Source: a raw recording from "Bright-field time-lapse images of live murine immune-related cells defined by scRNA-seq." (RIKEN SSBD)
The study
Single live mouse cells were filmed in bright field, then isolated by an automated cell picker and profiled by single-cell RNA sequencing, which gave each cell its type. One set covers three cell lines (T cell, leukemia, hematopoietic progenitor); the other covers primary peripheral blood mononuclear cells (CD4+ T, CD8+ T and B cells).

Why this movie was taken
It is one of many recordings pairing a cell's label-free appearance over time with its sequenced type. It was not chosen for an event and may be uneventful. The central cell is a primary B cell; any other cell in view is of unknown type. No treatment or stimulus is recorded; medium, temperature and substrate are unknown. Greyscale transmitted light, one focal plane, Nikon Ti2-E, 20x; brightness is optical contrast and depends on focus, not a reporter. 30 frames, 1 min apart, 0 to 29 min. The 32 x 32 µm crop was enlarged 4x (0.08 µm per pixel as shown), so finest detail is interpolated. It appears re-centred on the cell in each frame (inferred), so travel cannot be read from position and surroundings may shift.

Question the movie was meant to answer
What do this B cell's outline, size and internal texture look like, and do they change over 29 min?

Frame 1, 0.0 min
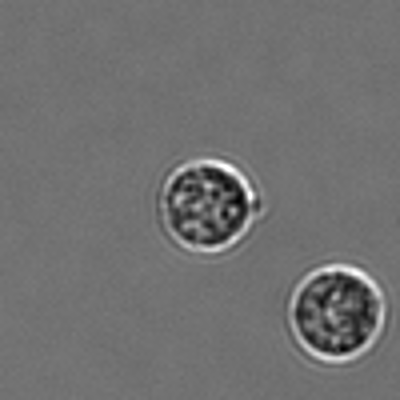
The central cell is a primary mouse B cell, identified by sequencing. A circulating B cell is usually small and quiescent, with a nucleus of condensed chromatin filling most of its volume and only a thin rim of cytoplasm holding a few mitochondria, ribosomes and other organelles. A cortex of actin and myosin under the membrane keeps such a cell round in suspension. In other studies, chemokine or antigen signals acting through their receptors remodel that cortex, so the cell polarises and crawls or spreads. With no stimulus recorded here, the movie probes how steady the resting form is over half an hour.

At the start the B cell is nearly circular and about 7 µm across, which fits a small, unactivated lymphocyte; it shows no leading edge or tail. Its sharp, continuous outline gives no sign of lysis. The mottled interior probably combines clumped chromatin and overlying organelles, though defocus contributes and the nuclear border cannot be traced. One small knob, about 1 µm, sits on the side of the cell: it could be a bleb where membrane has lifted from the cortex, a short protrusion, or an attached vesicle or fragment. Whether it retracts, grows or persists should help separate these. The neighbour, of unknown type, is similarly round and lacks an obvious knob.

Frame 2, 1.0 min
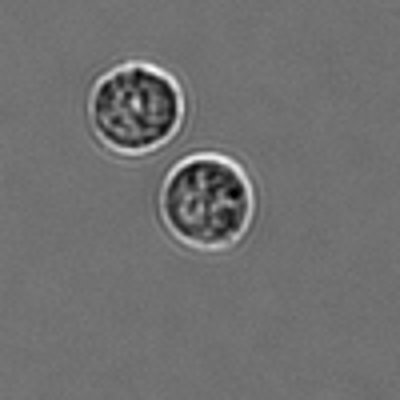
Both lymphocytes are probably being carried the same way across the dish, with the knobbed B cell moving faster. The crop has very probably switched from it to its companion. Read against the fixed background of the field, that needs about 12 µm of travel by the B cell and 7 µm by the companion, in the same direction. Without a switch, the centred cell would have moved about 21 µm in the minute while the other went 3 µm back the opposite way. On the likelier reading the B cell is now off-centre and upstream, and has closed on the companion from about 13 to 9 µm.

Both cells stay round and about 7 µm across, with no leading edge or tail. Fluid drift, or rolling along the floor, therefore explains the travel better than crawling does.

The small knob is no longer clear on either cell, so its loss does not depend on which is which. Blebs are typically drawn back by the cortex over one to two minutes (PMC4632591), but a fragment may have detached, or the cell may have turned so that the knob lies above or below focus. The rearranged mottling also fits rotation, or a change of focus, better than rebuilt chromatin.

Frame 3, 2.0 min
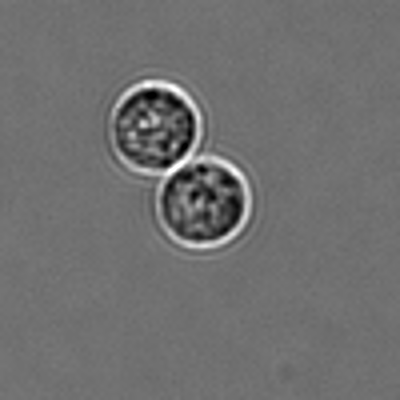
The B cell, now off-centre, catches up with its companion and touches it, closing a gap of roughly 2 µm until their rims meet. Read against the fixed background, both travel the same way, about 8 µm for the B cell and 5 µm for the companion, so contact comes because the faster cell was behind. Both stay round and about 7 µm across, with no leading edge or tail, which favours passive drift or rolling over a directed approach.

The rims merge along only a short stretch, and neither cell clearly flattens or spreads against the other. This fits cortices still under tension and a simple touch. In other studies, B cells engaging antigen push out actin-driven protrusions and spread within minutes (PMC6591008); nothing here shows that, and overlapping halos could exaggerate the contact. Whether the pair stays joined will test for adhesion.

The mottling is rearranged in both cells, including the dark spot near the central cell's edge. A cell rolling without slip at this speed would turn by well over 90° in a minute, so rotation, with focus drift and some organelle movement, remains likelier than rebuilt chromatin. The knob has not reappeared.

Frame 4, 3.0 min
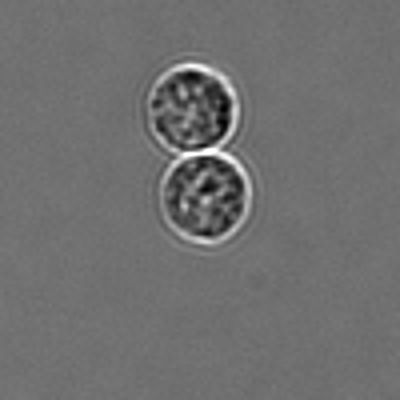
The B cell and its companion are carried on together, each about 8 µm in the same direction, while turning about each other: the line joining them swings by roughly 25°, yet their centres remain about 7 µm apart, one cell diameter. The B cell comes about 3 µm around its companion's edge. A faster cell pressing on one ahead of it, by drift or slow rolling, would probably produce this. Weak adhesion is possible, but two cells moving the same way at similar speed could stay in touch without it.

The shared rim is still a short stretch, and neither cell clearly flattens or spreads against the other, so there is no sign of a growing synapse-like contact. Both remain round and about 7 µm across with no leading edge, consistent with cortical tension outweighing adhesion.

Their mottling has again rearranged, and a simple in-plane turn does not account for it. Rolling out of the plane, focus drift or organelle movement could contribute; one-minute sampling cannot separate these.

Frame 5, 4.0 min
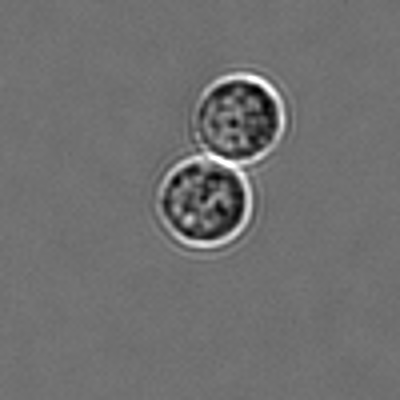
The B cell begins to work round its companion while they stay in contact: it travels about 4 µm around the companion's edge, swinging the pair's axis by roughly 30°, while their centres stay about 7 µm apart. Against the fixed background the B cell keeps moving at about 8 µm a minute but the companion slows to about 4–5 µm, so the contact neither holds the B cell back nor moves the two as one rigid doublet. That limits any adhesion to a weak one. The shared rim is still only 2–3 µm long, so the contact is not visibly spreading, and both round cells still lack a leading edge.

The mottling changes too much in both cells to show how far either has turned. Rolling or slipping of the B cell over its companion is the simplest reading of their different speeds.

Beside the contact, on its trailing side, the B cell's rim is faint and broken by a small fleck. A stretched membrane tether or small bleb is possible, but so is an attached fragment or a tilted, defocused edge; persistence would help decide.

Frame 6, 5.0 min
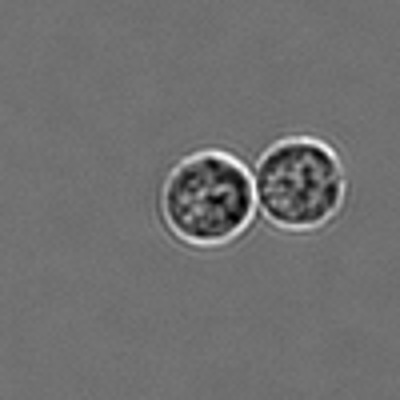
The B cell swings past its companion, which almost stalls: against the fixed background the B cell travels about 9 µm and the companion only about 2 µm. The pair's axis turns by nearly 60°, their largest turn yet, carrying the B cell about 7 µm around the companion's edge. B cells crawling in mouse lymph-node follicles average about 8 µm a minute (PMC9627044), so speed alone does not exclude crawling, but both cells remain round without a leading edge, and flow or passive rolling is likelier. Their centres stay about 7 µm apart and the shared rim remains short, so any adhesion is too weak to spread the contact or stop the B cell.

The companion has a dark, bent feature near its centre that recalls the minute before, but the overall match is no better than between unrelated views, so it cannot show how far that cell turned.

The B cell's fleck beside the contact has gone, leaving no visible tether there. Its rim is now interrupted on the far side instead; this could be an attached fragment or small bleb carried round by rotation, a separate feature, or a defocused edge.

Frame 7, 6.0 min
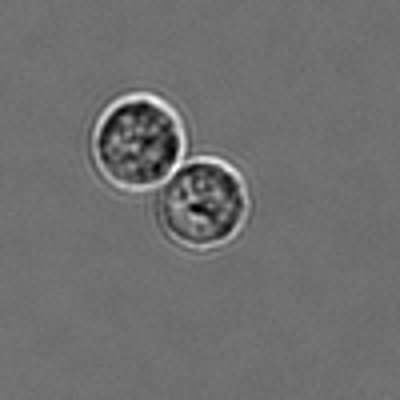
The B cell has rolled round to the downstream side of its companion, completing an overtaking turn while still in contact. The crop has very probably switched back to it. Read that way, against the fixed background the B cell travels about 8 µm and the companion about 4 µm in the same general direction, matching their earlier speeds; the axis swings by about 50° and the B cell moves about 6 µm around the companion's edge. Without a switch, the swing would be nearly 130° and the cells would have to change speed and direction abruptly. The B cell label is therefore fairly secure here: the cell centred now is most likely the one centred at the start.

The off-centre cell's strong rim and dark zone also resemble those of the cell centred a minute ago, though mottling alone cannot identify a cell. In the B cell, a compact dark bar and a smoother pale area now stand out, more likely through rolling or focus change than through reorganised chromatin or organelles within a minute.

Both cells remain round and about 7 µm across, without a leading edge, and their short contact has not broadened. This supports passive rolling with at most weak adhesion, not spreading or synapse formation.

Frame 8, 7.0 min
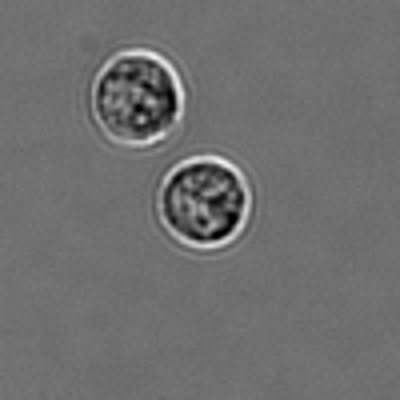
The two lymphocytes have come apart, so their contact, seen in every frame from 2 to 6 min, was reversible. The B cell, now ahead, keeps its pace of about 7 µm a minute against the fixed background while its companion manages about 4 µm, so it simply draws away: their centres move from about 7 to 10 µm apart, opening a gap of roughly 2–3 µm, while their axis turns by only 10–15°. Neither cell has a leading edge or tail, so unequal passive drift or rolling is likelier than crawling. The B cell's similar speed in contact and now suggests that adhesion, if any, was weak, as in a simple touch without the spreading of a synapse.

No tether is visible between them, though a thin one would escape this resolution. The companion's rim is broken over about 2 µm on the side facing the B cell. The membrane there could be locally deformed by the detachment, or carry a small bleb or fragment; a tilted, defocused edge is also possible. Recovery of a smooth rim would fit cortical recoil, but also rotation or refocusing.

Both cells otherwise stay round and about 7 µm across. The B cell's compact dark bar is no longer distinct, probably through rolling or focus change.

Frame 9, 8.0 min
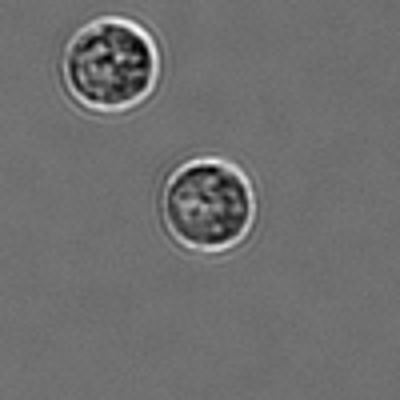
The B cell keeps pulling ahead of its companion, and no adhesion visibly holds them: their centres go from about 10 to nearly 14 µm apart, while their axis barely turns. Against the fixed background the B cell moves about 6 µm and the companion about 3 µm in the same general direction. Both remain round and about 7 µm across without a leading edge, so they are probably carried or rolled rather than crawling. By estimate, thermal motion could shift a loosely held cell this size a few micrometres a minute and turn it by tens of degrees, but it has no preferred direction, so it does not account for the B cell's sustained course.

The companion now has a continuous rim on the side facing the B cell, so the break was transient. Cortical recoil or bleb retraction could have smoothed it, but the interior pattern changed too, so rotation or refocusing is equally possible; no lasting membrane damage is apparent.

The B cell's interior is paler and its dark edge zone now lies elsewhere. Rolling plus a focus shift would probably do this without remodelled chromatin.

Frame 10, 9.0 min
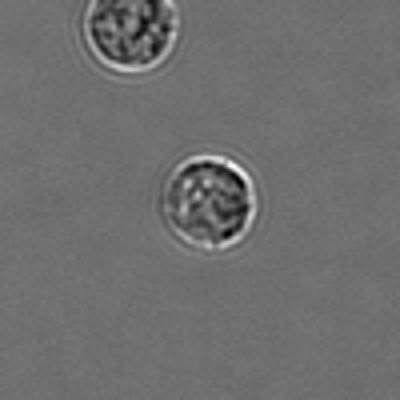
Both lymphocytes are still being carried the same way, and for this minute at nearly equal pace: the B cell moves about 9 µm and its companion, which has sped up, about 8 µm against the fixed background. Separation therefore slows, from about 14 to a little over 15 µm, while their axis swings by roughly 10° because their headings differ slightly. Both cells lack a leading edge or tail, so uneven flow, or rolling over an uneven floor, fits better than crawling away. No adhesion now visibly links them.

The B cell stays round and about 7 µm across. Several small bright spots now cluster on one side, and the dark edge zone extends along the other. The spots could be vesicles, mitochondria or gaps between chromatin clumps, newly brought into view by rolling or refocusing; newly formed organelles are not needed to explain them. A narrow nick and a faint stretch in its rim may be slight membrane irregularity or tilt; the outline does not bulge, so there is no clear bleb.

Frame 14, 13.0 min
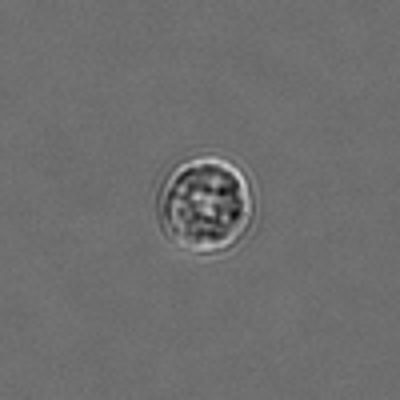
The two lymphocytes part for good within this view: their separation grows from about 15 to nearly 20 µm by 10 min, then the companion is outside the field from 11 min on. The B cell is outrunning it: against the fixed background it travels about 9 µm from 9 to 10 min while the companion travels about 5 µm, and it then goes on almost straight at 10–12 µm a minute. A round cell holding so steady a course is probably carried by flow or rolling along the floor; creep of the whole plate could add to it, but cannot explain the two cells' different speeds.

Left alone, the B cell stays round and about 7 µm across. It gains no leading edge, tail or lasting bleb, so the earlier contact has left no visible polarisation or spreading, and cortical tension probably still sets its shape. Its mottling rearranges every minute, showing that a touching partner is not needed for these changes. Rolling without slip at this pace would turn it by more than 150° a minute, and organelle movement may add to that. The rim thins at 11 min, strengthens at 12 and weakens again, so focus varies too. Nothing requires chromatin remodelling.

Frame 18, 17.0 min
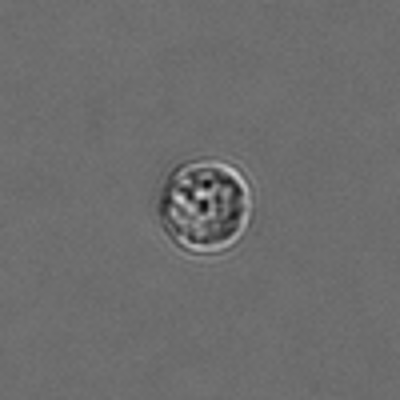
The lone B cell keeps its resting, unpolarised form while it is carried steadily across the dish. It covers about 47 µm in these four minutes, almost in a straight line, yet stays round and about 7 µm across, with no leading edge, tail or swelling. Cortical tension and volume still appear steady several minutes after its companion left, and travel without polarity still favours drift or rolling over crawling.

Its edge is less uniform. A small bright knot sits on the rim at 14 min and a nick elsewhere at 15. At 16 and 17 min the rim stays faint and broken over about 4–5 µm on one flank, roughly the side trailing in its travel, where the rim has been weak since about 9 min. Slight membrane ruffling, a small bleb or an attached fragment seen edge-on could do this, as could tilt, defocus or less even light as the cell changes place. The outline scarcely bulges there, so local cortical weakening is not established.

The interior keeps changing. Bright and dark patches at 16 and 17 min look alike in places, but no more than unrelated views of this cell do, so no structure can be followed and there is no sign that its turning slowed.

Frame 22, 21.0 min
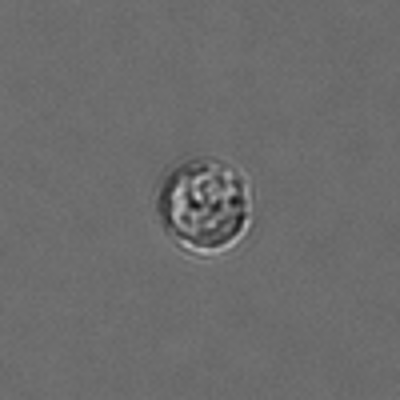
The B cell still behaves as a resting, unpolarised cell while drifting on at about 12 µm a minute in the same direction: it stays close to round and about 7 µm across, with no leading edge, tail or measurable swelling. At 20 min one side looks slightly angular, but the corner is gone a minute later, so it is no more than a fleeting irregularity of the cortex or a change of tilt.

A bright spot at 18 min, a ringed dark spot at 20 and a curl now each stand out in single frames, as expected if the cell rolls as it travels.

The weak flank is steadier. From 19 min a dark crescent up to about 1 µm wide lies there, outside a brighter inner arc, on the trailing side. It could be thin cytoplasm beside an off-centre nucleus, or a low membrane fold, if the cell glides without turning. A feature fixed to a rolling cell should move, however, so its constant side favours tilted illumination or defocus. The background has also dimmed gradually as the cell travelled, which fits movement into less even light; in a well, the curved surface of the medium deflects light near the wall (PMC10082838), though the cell's place in the well is unknown. The rim now also fades elsewhere, supporting an optical contribution.

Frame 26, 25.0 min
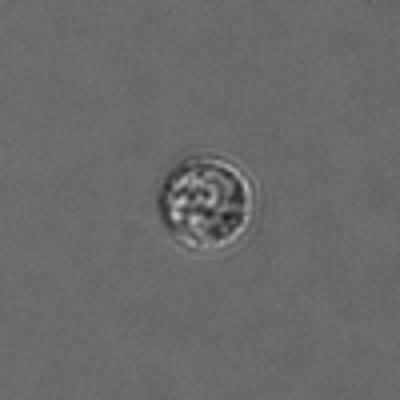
The B cell keeps its resting, unpolarised form as it drifts about 45 µm further in four minutes, still along a straight course: it stays about 7 µm across with no leading edge, tail or lasting bleb. Its outline is slightly elongated and angular at 23 min, but nearly circular a minute later. Cortical tension could have rounded up a small deformation that fast, although a non-spherical cell turning would look the same.

The dark crescent on the trailing flank remains at 22 min, is largely lost at 23 and 24, then returns on the same side at 25. While it is absent, the cell's rim and the dark band inside it look stronger, so changing focus or tilt probably explains much of the crescent. This weakens the alternatives of a fixed cytoplasmic crescent or membrane fold.

Inside, the pattern still changes each minute; curved bands near the stronger rim appear only at 25 min. Rolling and organelle movement probably contribute, and no lasting reorganisation of nucleus or cytoplasm can be identified.

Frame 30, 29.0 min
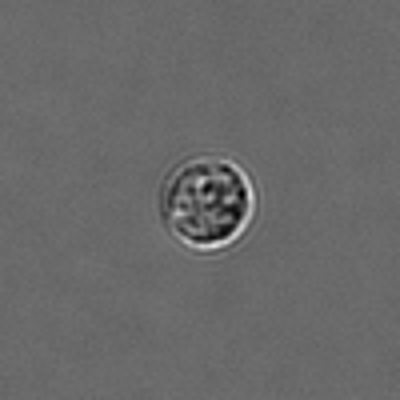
The B cell ends the recording still in its resting form and still being carried along, now at 11–16 µm a minute, the fastest it has moved since its companion left. It stays nearly round and about 7 µm across, with no leading edge, tail or measurable swelling. At 28 min its rim carries a small corner opposite the dark crescent, but a minute later the edge there is smooth. A brief bleb pulled back by cortical actomyosin is possible, as is a surface irregularity turned out of view.

The crescent is strong at 26 min, weak at 27, strong at 28 and almost gone at 29, always on the trailing side. The opposite rim brightens as it fades, which further favours focus or tilt over a cytoplasmic structure. Dark spots inside cannot be followed securely between frames, so rolling and organelle movement remain likely contributors.

Over 29 min, then, outline and size hold steady while the cell travels about 300 µm. Its mottling fluctuates, and its bright rim has weakened to about half its early strength, most of all on the trailing flank; that trend is probably optical. This fits quiescence but cannot prove it. The early crop switches leave the same cell probably in view throughout.

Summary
The cell behaves like a resting lymphocyte that is carried across the dish. In such cells a large nucleus leaves little cytoplasm (PMC8863768), and a tense actomyosin cortex keeps the cell round; this movie shows the shape, not those molecules. At 0 min two separate round cells, each about 7 µm across, are in view; a small knob on one is clear on neither at 1 min. Read against the fixed background, both move the same way. The knobbed cell is faster, touches its companion from 2 to 6 min, rolls or slips round it at an undiminished 8–9 µm a minute, and draws ahead by 7 min. They are nearly 20 µm apart by 10 min, and only the faster cell remains in view from 11 min. It stays round, apart from brief irregularities, to 29 min, with no leading edge, tail or measurable swelling, while travelling about 300 µm almost straight. Rolling, with organelle movement and focus drift, probably explains why its mottling changes almost every minute. Neither contact nor separation is followed by visible spreading or polarisation.

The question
Largely answered. The cell has a nearly circular outline, a diameter of about 7 µm and a coarsely mottled interior of dark and pale patches. Outline and size hold steady; slight angularity at 20, 23 and 28 min is short-lived. The mottling fluctuates, and no internal structure can be followed reliably from one minute to the next. One slow trend does appear: the bright rim weakens to about half, most on the trailing flank, where a dark crescent comes and goes from 19 min. The background dims along the way, so uneven light or focus probably causes it. One focal plane cannot separate nuclear or organelle change from rotation or defocus. The crop very probably follows the companion from 1 to 5 min and the first cell otherwise, so that first cell is most likely the sequenced B cell. Quiescence is consistent with the images but not proven; three other B cells of the same collection do elongate or put out protrusions.

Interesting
First, a round cell with no visible polarity travels about 300 µm on a straight course at 6–16 µm a minute. Follicular B cells crawl at similar speeds (PMC9627044), but without polarity, flow or rolling is likelier; another mostly round B cell of the collection is displaced about 155 µm, while two that change shape stay within about 5 µm. Confidence is high for the travel and moderate for a passive cause. Inert beads in the same well would test it.

Second, the faster cell overtakes its companion in contact, without slowing or lasting deformation. Confidence is high for contact, moderate for the identities and low for any adhesion. Tracking labelled cells in the uncropped field, with integrin-blocking antibodies, would test it.

Third, the interior pattern turns over within a minute while the outline holds. By estimate, rolling without slip at this pace would turn the cell by 100° or more each minute; I am confident of the change but not its cause. Rapid z-stacks with nuclear and mitochondrial dyes, in free and gently tethered cells, would separate these. The knob of about 1 µm at 0 min, a bleb, vesicle or fragment, needs imaging every second with a membrane dye.

